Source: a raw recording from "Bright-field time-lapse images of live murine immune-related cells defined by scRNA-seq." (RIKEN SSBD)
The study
The depositors filmed single live mouse cells, isolated each with an automated cell picker and profiled it by single-cell RNA sequencing, which gave its type. One set covers three cell lines (T cell, leukemia, hematopoietic progenitor); the other covers primary blood CD4+ T, CD8+ T and B cells.

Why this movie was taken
It is one of many recordings made to pair label-free images of a live cell with its sequencing-defined type, and was not chosen for any event. This cell was assigned to the leukemia line; the three lines were imaged as a mixture (inferred from the file name). No treatment or control is recorded; medium, temperature and substrate are unknown. Greyscale bright field, 20x objective, one focal plane; brightness is optical contrast and depends on focus, not a reporter. 30 frames, 1 min apart, 0 to 29 min, no printed clock. The field is 32 x 32 µm, enlarged 4x to 0.08 µm per pixel, with fixed contrast and no frame averaging. The crop appears re-centred on the cell in each frame (inferred), so travel across the dish cannot be read.

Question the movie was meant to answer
What do the outline, surface and internal texture of this cell look like over 29 min, and do they change?

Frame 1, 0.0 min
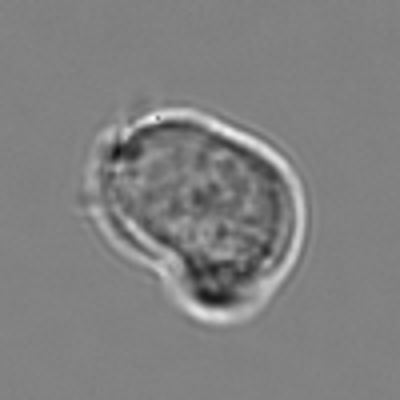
The subject is a single live mouse cell later assigned by its RNA to a leukemia line. Blood-derived cells like this grow in suspension or loosely attached. A contractile actin-myosin cortex under the membrane sets their outline, pushing out ruffles where actin polymerises and blebs where membrane detaches from the cortex, while a large nucleus fills much of the interior. The recording asks how stable surface and texture are over half an hour, with no stimulus recorded.

The cell is already asymmetric, about 16 µm across, rather than a resting sphere. Its broad body has a smooth, convex margin on one side, but narrows at a notch into a rounded lobe packed with dense, refractile material, probably organelles and vesicles displaced by the nucleus. A pale, organelle-poor margin runs along the flank beside the notch, bounded by two lines, which suggests a thin membrane fold or shallow bleb. The end away from the lobe has a frayed edge and a dense spot, possibly small ruffles. The mottled centre fits a nucleus overlain by cytoplasm, though one focal plane shows no clear nuclear envelope.

The continuous boundary suggests an intact cell. The lobe could be a uropod-like rear, a bleb or a lobed resting shape; its movement should help distinguish them.

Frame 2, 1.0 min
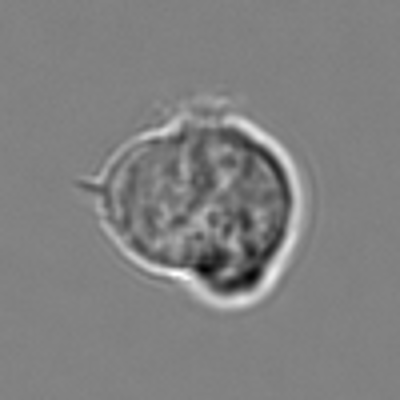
The cell is reshaping its surface within a minute while keeping its overall polarity. The pale margin beside the notch is gone, and that flank now has a single convex edge, so the fold or shallow bleb has probably been pulled in or refilled with cytoplasm. A fainter pale rim now underlies the opposite end, where the cell bears a thin spike about 2 µm long. The spike may be an actin-bundle filopodium, a ruffle seen edge-on or a retraction fibre; one frame cannot say which. The formerly smooth side has a frayed stretch with faint fringes beyond it, which fits new ruffles rising out of focus.

The lobe is shorter and broader but still holds the dense material. Blebs in other cells retract over 1 to 2 min (PMC4632591), so a lobe that has lasted one minute could still be a bleb; only the dense contents hint at a uropod-like rear. The changed internal texture could reflect organelle movement, but also rolling or a focus shift.

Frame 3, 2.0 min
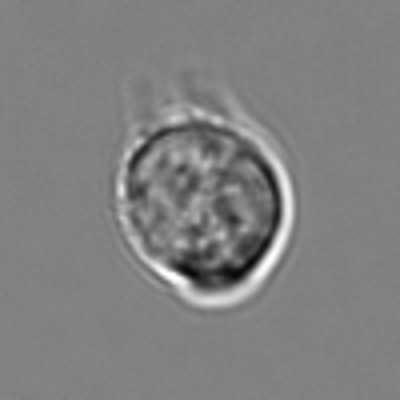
The cell is pulling its body into a rounder, more compact shape while extending thin membrane from the side opposite the lobe. The end that bore the spike has drawn in, narrowing the cell from roughly 16 to 14 µm, and the spike is no longer visible. Cortical actomyosin tension could do this, with the body thickening as its outline shrinks, though rolling could also shorten the profile.

The faint fringes seen a minute ago have become several veil-like projections reaching at least 4 µm beyond the body. Their low contrast and lack of granules fit thin, actin-driven ruffles partly out of focus, which strengthens the earlier ruffle reading.

The lobe has flattened into a shallow bulge, still marked by the notch and dense material. Ruffles facing a dense pole suggest a front-rear axis, but the lobe's partial absorption makes a stable uropod less certain, and the re-centred crop cannot show whether the cell is migrating.

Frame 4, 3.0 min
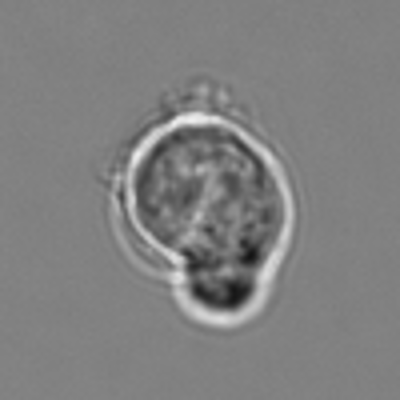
The cell squeezes its dense pole back out into a distinct lobe, reversing the flattening seen a minute ago. The lobe now stands about 5 µm beyond a neck with a sharp notch on one side and a gentler inward curve on the other. Dense, probably organelle-rich material fills its tip and flanks the neck. Actomyosin tightening at the neck could push cytoplasm into a softer pole, although rolling could also bring the lobe back into profile. Its return at the same pole, still loaded with organelles, favours a pulsing uropod-like rear over a one-off bleb.

A thin membrane sheet again borders the flank beside the notch, about 2 µm outside the main boundary, with small projections at its far end. Its faint edge and lack of granules now favour a thin fold or ruffle over a thick, cytoplasm-filled bleb. Opposite the lobe, the long veils have given way to short, knobbly projections, so the ruffles have probably folded back, though a focus change may also sharpen them.

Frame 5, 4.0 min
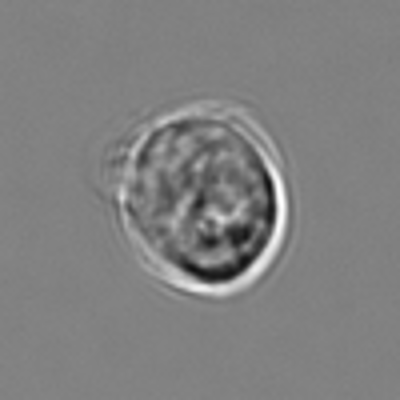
The cell takes its dense lobe back into the body and becomes a nearly smooth ovoid, shortening from about 17 to 15 µm while its width stays near 13 µm. The neck and notch are gone, but dark, probably organelle-rich material still lines that pole and forms clumps a few micrometres inside it. A contracting lobe cortex, or relaxation of the neck, could let cytoplasm flow back. Rolling could also tuck the lobe under the body, and the uneven rim and altered texture allow for that tilt.

The lobe has now flattened, emerged and flattened again within a few minutes. If this is not rolling, it fits fluctuating cortical tension, as seen in other rounded cells, better than a stable uropod; the dense pole is the more lasting feature.

The broad fold beside the former notch has collapsed to a narrow border, and the knobbly projections opposite have given way to a thin, smooth membrane margin. Faint ruffles persist only on one flank, so surface activity has become more localised.

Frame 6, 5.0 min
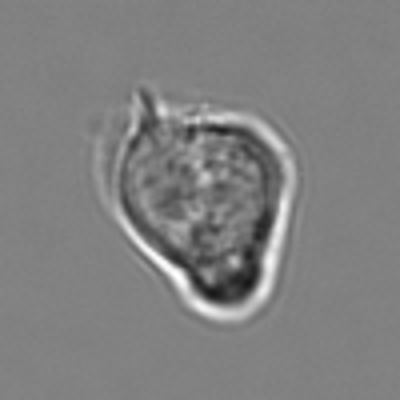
The cell pushes its dense pole out again, turning the ovoid into a pear about 16 µm long. The lobe is about 6 µm wide, and its flanks now taper into the body with shallow inward curves instead of a tight neck. Contraction of the cortex along these flanks could drive cytoplasm and organelles into the pole. Dark, probably organelle-rich material caps the tip and trails up one flank. Repeated emergence at the same loaded pole makes random tension fluctuations less convincing than I suggested at 4 min. It favours a lasting rear-like polarity with pulsing contraction, though rolling remains possible.

At the opposite end, the cell raises a tapered projection about 3 µm long, broad at its base, probably a folded ruffle or bundled actin protrusion. A thin veil borders the neighbouring flank. A smooth line inside the opposite flank could be the nuclear edge, but a focus change may contribute to it and to the finer internal texture.

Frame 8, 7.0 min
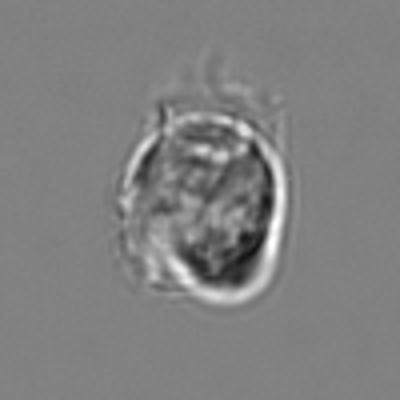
The cell draws its dense lobe back in for a third time while ruffling spreads over much more of its surface. The lobe first shortens into a shallow cap between two notches, then merges into an ovoid about 15 µm long. Dark, probably organelle-rich material still lines that pole, so the loaded pole again outlasts its shape changes, as expected if cortical contraction pulses there.

The flank that bore a thin veil breaks into small ruffles, then carries a crumpled fold reaching close to the dense pole. Actin-driven folds may be sweeping rearward, or rolling may be bringing new ones into profile. Ruffling this near the lobe weakens my earlier picture of ruffles confined to a front. Opposite the lobe, faint veils now reach nearly 5 µm, and a narrower spike persists, probably the remnant of the tapered projection.

A dark line crossing the interior could be a nuclear cleft or an overlying fold; its shifting position makes the nuclear edge I suggested at 5 min less certain.

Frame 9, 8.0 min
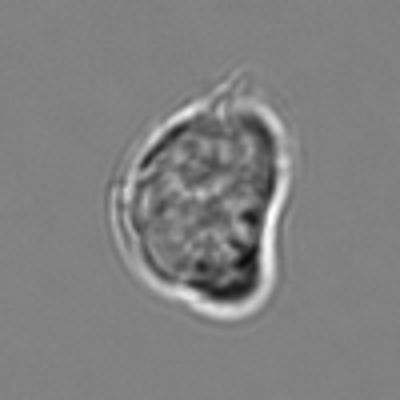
The cell pushes its dense pole out a further time, but now by bending rather than by forming a tight neck. The flank that was smoothly convex at 7 min curves inward, while the opposite flank has only a shallow notch, and the cell lengthens from about 15 to 17 µm. Stronger cortical contraction on one side could produce this bean shape and squeeze cytoplasm toward the pole. Dark, probably organelle-rich material still lines the tip and gathers beside the inward curve, supporting a lasting polarity with pulsing shape, though rolling could also reveal the bend.

The crumpled fold has smoothed out: that flank is now broadly convex, with a thin membrane edge about 1 µm outside it. Cytoplasm may have filled the fold's base, or the fold may have flattened against the body. Opposite the lobe, the broad veils have given way to a forked, tapered projection about 3 µm long, probably a collapsed ruffle. Ruffling has therefore become localised again, so its spread at 7 min was brief.

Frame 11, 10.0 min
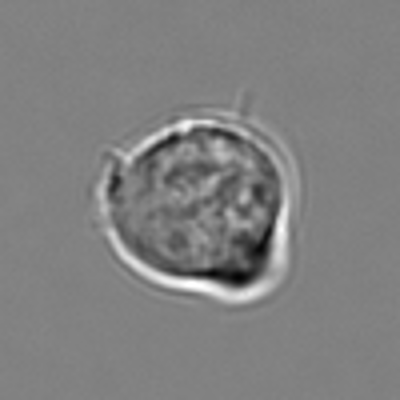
The cell first ruffles with its dense pole still pushed out, then compacts its body and most of that lobe within a minute. At 9 min it is still about 17 µm long, with the inward-curved flank straightened, and the end opposite the lobe has broken into a cluster of pleated projections up to about 3 µm long. By 10 min the cell is nearly round, about 15 µm across, and its lobe is a blunt corner beside a shallow inward curve. Cortical tension spread more evenly around the cell could draw it toward a sphere, though tilting of the long axis would also shorten it.

Most ruffles have collapsed, leaving a faint stub and a small fold with a dark pocket on one flank. Ruffles spread as the lobe withdrew at 7 min but flared here while it was out, so the two are probably not tightly coupled. Dark, probably organelle-rich material still fills the corner, so polarity outlasts another shape change. Its broad, soft edge suggests that the pole may be partly out of focus.

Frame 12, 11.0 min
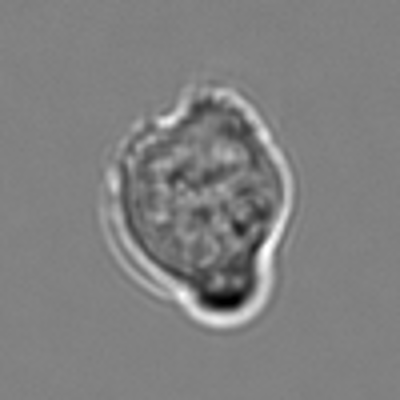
The cell reverses its compaction and stretches at both ends at once, reaching about 19 µm, its longest body so far, as it narrows from roughly 15.5 to 14 µm. Contraction around the middle could squeeze cytoplasm toward both poles, but the projected area also grows by about a tenth, so flattening, or tilting back into profile, probably contributes. The blunt corner re-emerges as a rounded lobe about 6 µm wide, with an inward curve on one flank and a sharp notch on the other. Its return at the same pole again supports lasting polarity.

The opposite end now bulges as a broad, blunt protrusion with a ragged, finely textured tip. It looks thicker than the earlier veils, so cytoplasm has probably followed the membrane outward. The pocketed fold is gone; that flank is now scalloped, and a thin fold runs about 1 µm outside it down to the lobe's notch.

I read the lobe's dark cap too confidently as organelles: its steep, curved surface could also produce that contrast. Two small bright spots behind the cap are better candidates for vesicles or granules.

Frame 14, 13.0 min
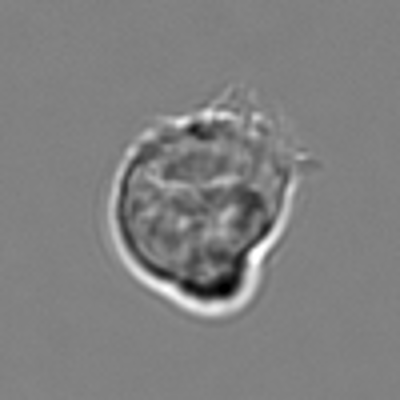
The cell throws its end opposite the dense pole into two large protrusions, then pulls both back within a minute. At 12 min the blunt bulge has become a thick, tapered horn with granular contents, stretching the cell to about 21 µm. This supports the idea that cytoplasm followed the membrane outward. A thinner spike about 4 µm long rises beside it across a taut, concave edge, probably a folded ruffle or bundled actin. By 13 min the body is about 16 µm long, leaving faint pleats and a small out-of-focus remnant. Actin pushing followed by cortical contraction would explain this, and failed anchorage could favour collapse, though tilt may exaggerate the shortening.

The dense pole stays out through the extension, then broadens and shortens, keeping its notch on one flank, so the two ends are not simply trading volume.

A smooth-edged oval about 7 µm wide appears behind the horn and persists as a flatter, arc-bounded region. It could be a nuclear lobe, a ruffle seen face-on or a large vacuole; one focal plane cannot decide.

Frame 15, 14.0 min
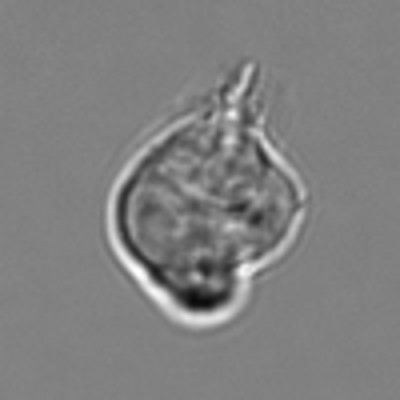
The cell gathers its scattered pleats into one narrow projection while squeezing its dense pole out again. The ragged front draws to a point flanked by smoother, nearly straight margins, and a spike about 4 µm long rises from a cluster of small ruffles there. Actin could be bundling or folding ruffle membrane into this spike, while cortical tension pulls the neighbouring surface taut; a fold turning edge-on would look similar. A faint veil remains outside one flank.

At the dense pole, the notch deepens on one side and the flank above it bulges, widening the body from about 15 to 16 µm. Local cortical contraction at the notch could push cytoplasm both ways. Rear lobe and front projection now extend together, as at 11 min.

The arc-bounded region has gone, leaving only a short oblique line, which favours a surface fold over the nuclear lobe or vacuole considered earlier, though rolling could also hide it. Two bright spots sit behind the cap, as at 11 min, but no such pair was visible at 12 or 13 min, so they may not be the same granules.

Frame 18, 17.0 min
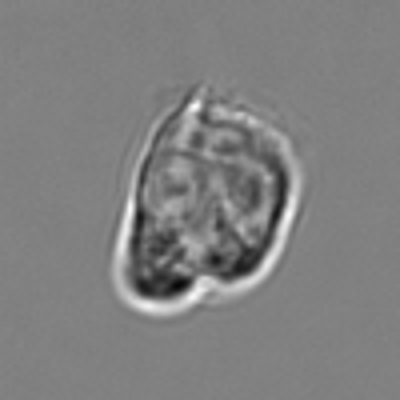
The cell nearly erases its rear notch, then reforms it and splits that end into two bulges. At 15 min the notched flank is almost straight and the cell is teardrop-shaped. By 16 min a neck returns, and cytoplasm in the neighbouring flank juts over it, with a thin fold outside. By 17 min that flank forms a broad bulge reaching almost as far as the lobe, with a cleft between them, and the body has narrowed from about 15 to 13 µm. A contractile band at the cleft could drive this, though rolling could also bring the two bulges side by side.

The dense lobe now points about 35° away from its direction at 14 min, partly because the new bulge shifts the cell's centre. The front does not follow, so the two poles are not locked exactly opposite each other.

Dark contrast lines both bulges, supporting the view that curvature contributes to the cap, but coarse specks extending inward from the lobe still favour organelles there.

At the front, the long spike gives way to a faint, dome-like veil, then a pleated flap, and finally a short spike, so ruffles spread and fold within minutes. Internal lines change in every frame, again favouring surface folds over a fixed nuclear edge.

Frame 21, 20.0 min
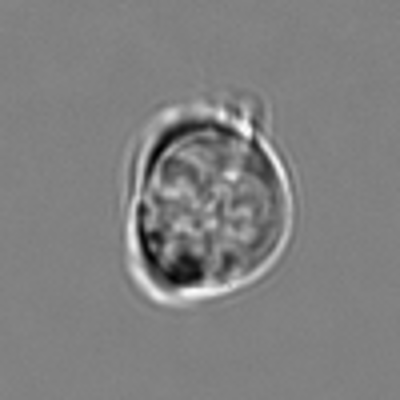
The cell runs a full cycle of compaction, extension at both ends and recoil. By 18 min the two rear bulges have merged and the front spike is gone, leaving a compact body about 15 µm across. By 19 min it reaches nearly 20 µm, with a blunt, granule-poor front protrusion and a rear lobe about 6 µm wide behind a renewed neck. By 20 min both have pulled in, leaving an ovoid about 16 by 13 µm with small ruffles at one front shoulder. The width hardly changes as the cell extends, while the projected area grows by about a tenth and then falls again. That does not look like simple squeezing around the waist; the cell could flatten and thicken again as tension changes, or tilt.

At 20 min a smooth arc bounds the granular interior beneath a dark frontal crescent, and a fainter arc lay behind the protrusion at 19 min. It could be the nuclear edge, which I discounted too strongly, or cortex left beneath a bleb-like cap.

At the rear, dense clumps lie at the neck and then inside the rounded pole, favouring organelles over rim curvature alone.

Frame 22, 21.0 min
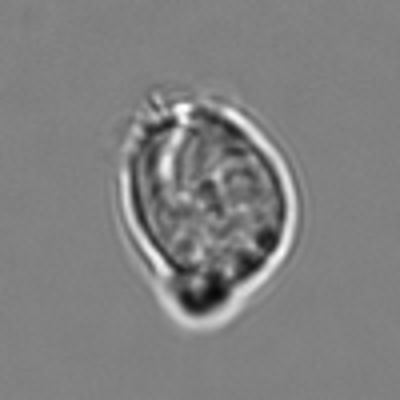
The cell starts another extension from its compact state, squeezing cytoplasm into the dense pole while lengthening from about 16 to 18 µm. A rounded lobe about 6 to 7 µm wide re-emerges between shallow inward curves, so cortical contraction there probably tightened again. Dense material now lies partly in the lobe and partly as separate clumps up the neighbouring flank, which rim curvature alone would not explain and which again favours organelles.

Those clumps were mostly along the other flank a minute ago, and the small ruffles have switched from one front shoulder to the other. The dense pole itself has turned by only about 15°, so the cell has not simply turned in the plane of the dish. Rolling about its long axis would exchange both flanks, although new ruffling and internal flow could also do this.

The crescent has left the front, but a dark band bounded by a thin line, 1 to 2 µm inside the edge, now runs down the flank opposite the clumps. The clear pocket may have shifted sideways or rolled with the cell, so the bleb-like cap and the nuclear edge both remain possible. A bright streak about 6 µm long runs inward from the front, probably a surface fold or cleft.

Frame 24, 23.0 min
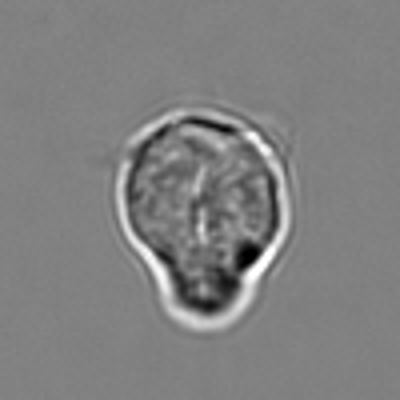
The cell tightens a neck on both sides of its dense pole while its front quietens, turning the tapered ovoid into a bulb shape with little change in length (about 18 µm) or width (14 µm). At 22 min one flank has a notch and the other still slopes straight; by 23 min both curve inward around a lobe about 7 µm wide. Cortical contraction spreading around the neck could do this, though tilt could also expose its second side.

The flank clumps merge into a band, then become one dense spot about 2 µm wide at the neck as the lobe turns paler. Organelles may be held there while clearer cytoplasm fills the lobe, although focus may deepen the spot.

At the front, ruffles switch shoulders again, beside a shallow, pale cap, and then collapse to a smooth margin. The clumps keep to their flank meanwhile, so this switch needs no whole-cell turn, which weakens my suggestion at 21 min. A broken axial streak at 23 min could be a surface fold or nuclear cleft.

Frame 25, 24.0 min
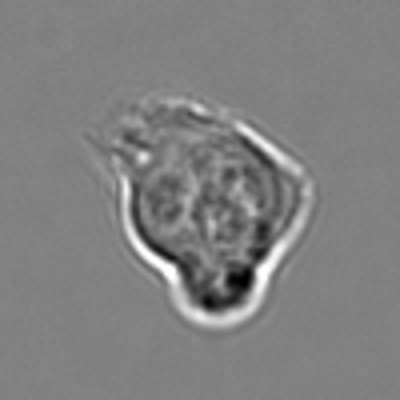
The cell re-activates its quiet front while keeping the rear neck closed, widening from about 14 to 15 µm with little change in length. Pleated ruffles now reach about 3 µm from the front shoulder opposite the clump-bearing flank, so renewed actin-driven protrusion is likely after only a brief lull.

The clump-bearing flank pushes out into an angular corner, with a nearly straight edge running from it toward the front. Beneath the corner, a smooth arc separates the granular interior from a clear strip up to about 2 µm wide. Cytoplasm may be filling a bleb-like pocket over remaining cortex, but the straight edge and sharp corner better fit a taut membrane fold; the arc could also be the nuclear edge.

The lobe persists as its dense contents change: dark material now lies inside it, with two smaller clumps trailing up the flank. If these came from the spot at the neck, the neck does not firmly hold organelles back, weakening my 23 min suggestion. The axial streak has mostly dissolved into patches, favouring a surface fold over a stable nuclear cleft, though rolling could contribute.

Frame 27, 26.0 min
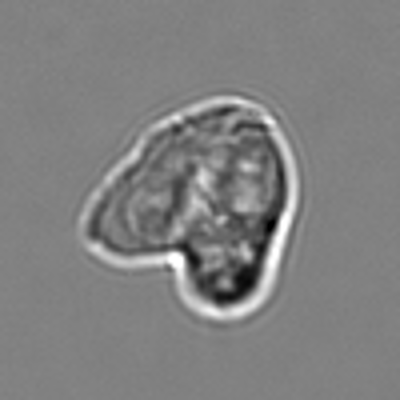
The cell compacts briefly, then moves its main protrusion from the front to the flank opposite the dense clumps. By 25 min the angular corner has rounded off, the lobe has shortened to a cap, and the ruffles have given way to a few narrow spikes up to about 3 µm long, probably folded membrane or bundled actin. By 26 min the spikes are gone and that flank swells into a smooth, blunt bulge, meeting the re-extended lobe at a nearly right-angled notch. Contraction at the notch could drive cytoplasm into both, as suggested at 17 min. A dense clump keeps its place on the other flank, making large-scale rolling less likely.

Inside the bulge, an arc leaves a clear strip about 2 to 3 µm wide. The arc beneath the old corner has vanished, so such arcs track local protrusions, favouring residual cortex or a fold over a fixed nuclear edge. A dark line beside a bright axial band reappears, so a surface crease or a nuclear cleft moving in and out of focus remains possible.

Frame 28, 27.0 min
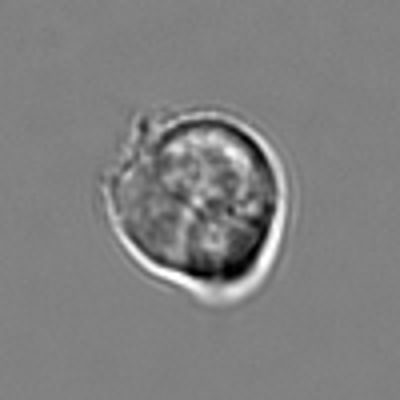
The cell recoils almost everywhere at once, pulling in both the side bulge and the dense lobe to become a near-round body about 14 to 15 µm across, down from about 18 µm. Its projected area falls by about a fifth within the minute, so the cell must be thickening out of the plane, tilting, or both. Higher cortical tension around the whole cell could cause that thickening, as in the recoil at 20 min. The right-angled notch opens into a shallow curve, and the lobe shrinks to a low bump. The bump's broad, soft rim suggests that part of the lobe lies out of focus, so tilt may exaggerate its withdrawal.

Where the bulge met the front, the cell now bears ragged pleats and a spike about 2 µm long. Surplus membrane from the collapsing bulge has probably crumpled there, though new actin-driven ruffling could look alike.

The bulge's inner arc has gone with it, again favouring residual cortex or a fold. Dark material still lines the rear pole and lower flank, so polarity survives the rounding. A granular, dome-shaped region now fills the front half; it could be nucleus, but one focal plane cannot separate this from overlying cytoplasm.

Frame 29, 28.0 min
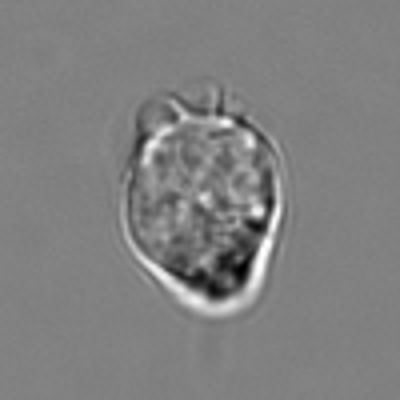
The cell leaves its rounded state by narrowing from about 14 to 13 µm and drawing its dense pole into a broad, neckless taper, while the front sends out new thin membrane. Squeezing along the flanks could push cytoplasm rearward, although the pole's crisper rim shows that tilt or focus also changed.

At the front, the ragged pleats give way to a rounded, granule-poor flap about 3 µm wide and, beside it, a spike about 2 µm long in a faint veil. The flap's low contrast and rib-like edge favour a thin ruffle, but its smooth curve could also be a small bleb.

Separate dark clumps are now distinct inside the pole, again supporting organelles. Two bright spots, one central and one beside a flank clump, lie within about 0.6 µm of their places at 27 min, fitting granules or vesicles. The mottling around them cannot be matched with the previous minute, so rolling is not excluded.

The dome-shaped region has dissolved into even mottling, which weakens my suggestion that it was the nucleus.

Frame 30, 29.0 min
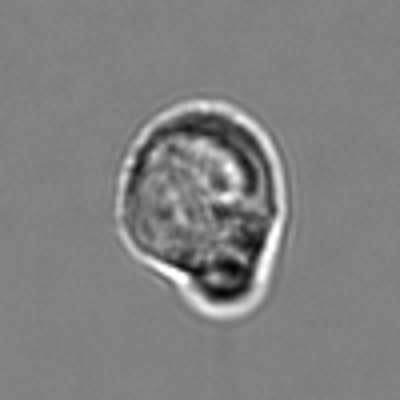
The cell squeezes its dense pole back into a lobe while replacing its front ruffles with a smooth, dome-like cap. The taper becomes a lobe about 6 µm wide behind a notch on one flank, and the cell lengthens from about 16 to 17 µm. Contraction at the notch could drive cytoplasm rearward as pressure swells the front.

Beneath the cap, an arc separates the granular interior from a clear crescent about 2 µm wide that continues down the clump-bearing flank. As at 20 min, this fits a bleb-like pocket over residual cortex. The brighter, more uniform rim shows that focus or tilt also changed, so the nuclear edge remains possible. The two bright spots from 28 min cannot be matched confidently, which weakens my granule tracking.

Over 29 min, the cell keeps one dense pole and an unbroken outline while its lobe, ruffles and internal texture change within minutes. That favours lasting polarity with a pulsing cortex, although its movement across the dish remains unknown.

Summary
This cell, typed by RNA as leukemic, probably gets its shape from a contractile actin-myosin cortex pressurising its cytoplasm and from actin-driven ruffling at its surface. Neither is labelled, so these mechanisms are inferred. One dense pole persists throughout. It protrudes as a lobe at 0, 3, 5 and 8 min, flattens or merges at 2, 4, 7 and 10 min, and keeps cycling irregularly to 29 min. The lobe's direction swings by about 50° between 12 and 17 min and returns by 25 min. The opposite end mostly bears veils, pleats and spikes that form and collapse within minutes, although ruffles sometimes spread along the flanks. The cell reaches about 21 µm at 12 min with a thick, granular horn, then recoils to about 16 µm by 13 min. It extends at both ends again at 19 min and recoils by 20 min. The front quietens at 23 min, when a two-sided neck makes the cell bulb-shaped, and ruffles return at 24 min. A side bulge at 26 min gives way to near-rounding at 27 min. The lobe is out again at 29 min beneath a smooth frontal cap.

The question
The movie answers the outline and surface parts clearly: both change within a minute, while the cell shows no sign of rupture. The outline goes from notched (0 min) to pear-shaped (5), rounded with a corner lobe (10), bulb-shaped (23) and lobed again (29). The surface goes from a spike and veil (5) to pleats (13) to nearly smooth (23, 29). Length changes by nearly 2 µm on average from one frame to the next, at least as much as between frames further apart, so one frame per minute is too slow to time the lobe cycle. Internal texture is answered only partly. Dark material recurs at one pole, but the mottling usually matches the next frame hardly better than an unrelated one, and focus or tilt can alter arcs, streaks and spots. The features are not uniform in this line: of three other leukemia-line recordings, one keeps a knobbed, dark tail opposite a ruffling front, while two protrude from changing sides.

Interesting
1. The dense pole outlasts many lobe cycles (0 to 29 min), which could mean lasting uropod-like polarity with organelles gathered at the rear. In T cells, mitochondria (PMC3428288) and the microtubule-organizing centre (PMC2808253) lie in the uropod. I am fairly confident of the persistence, but not of the uropod. Uncropped tracking with live mitochondrial, centrosome and ezrin labels would test it.

2. Both ends can extend together (11, 12, 19 min) and then recoil (13, 20); the cell also recoils after a side bulge (27). Projected area rises and falls with length, while width changes little. This could reflect changes in whole-cell cortical tension that flatten and thicken the cell, instead of volume traded between ends. My confidence is moderate because tilt would give the same signature. Fast z-stacks would separate tilt from shape change; a myosin reporter and blebbistatin, compared with vehicle, would test contractility.

3. Smooth arcs bound clear crescents beneath frontal caps or side bulges (20, 26, 29 min). These could be bleb-like pockets over residual cortex, perhaps a second kind of protrusion besides ruffles. My confidence is low, since the nuclear edge or a fold could look alike. Imaging DNA, membrane and F-actin together in three dimensions would distinguish them.

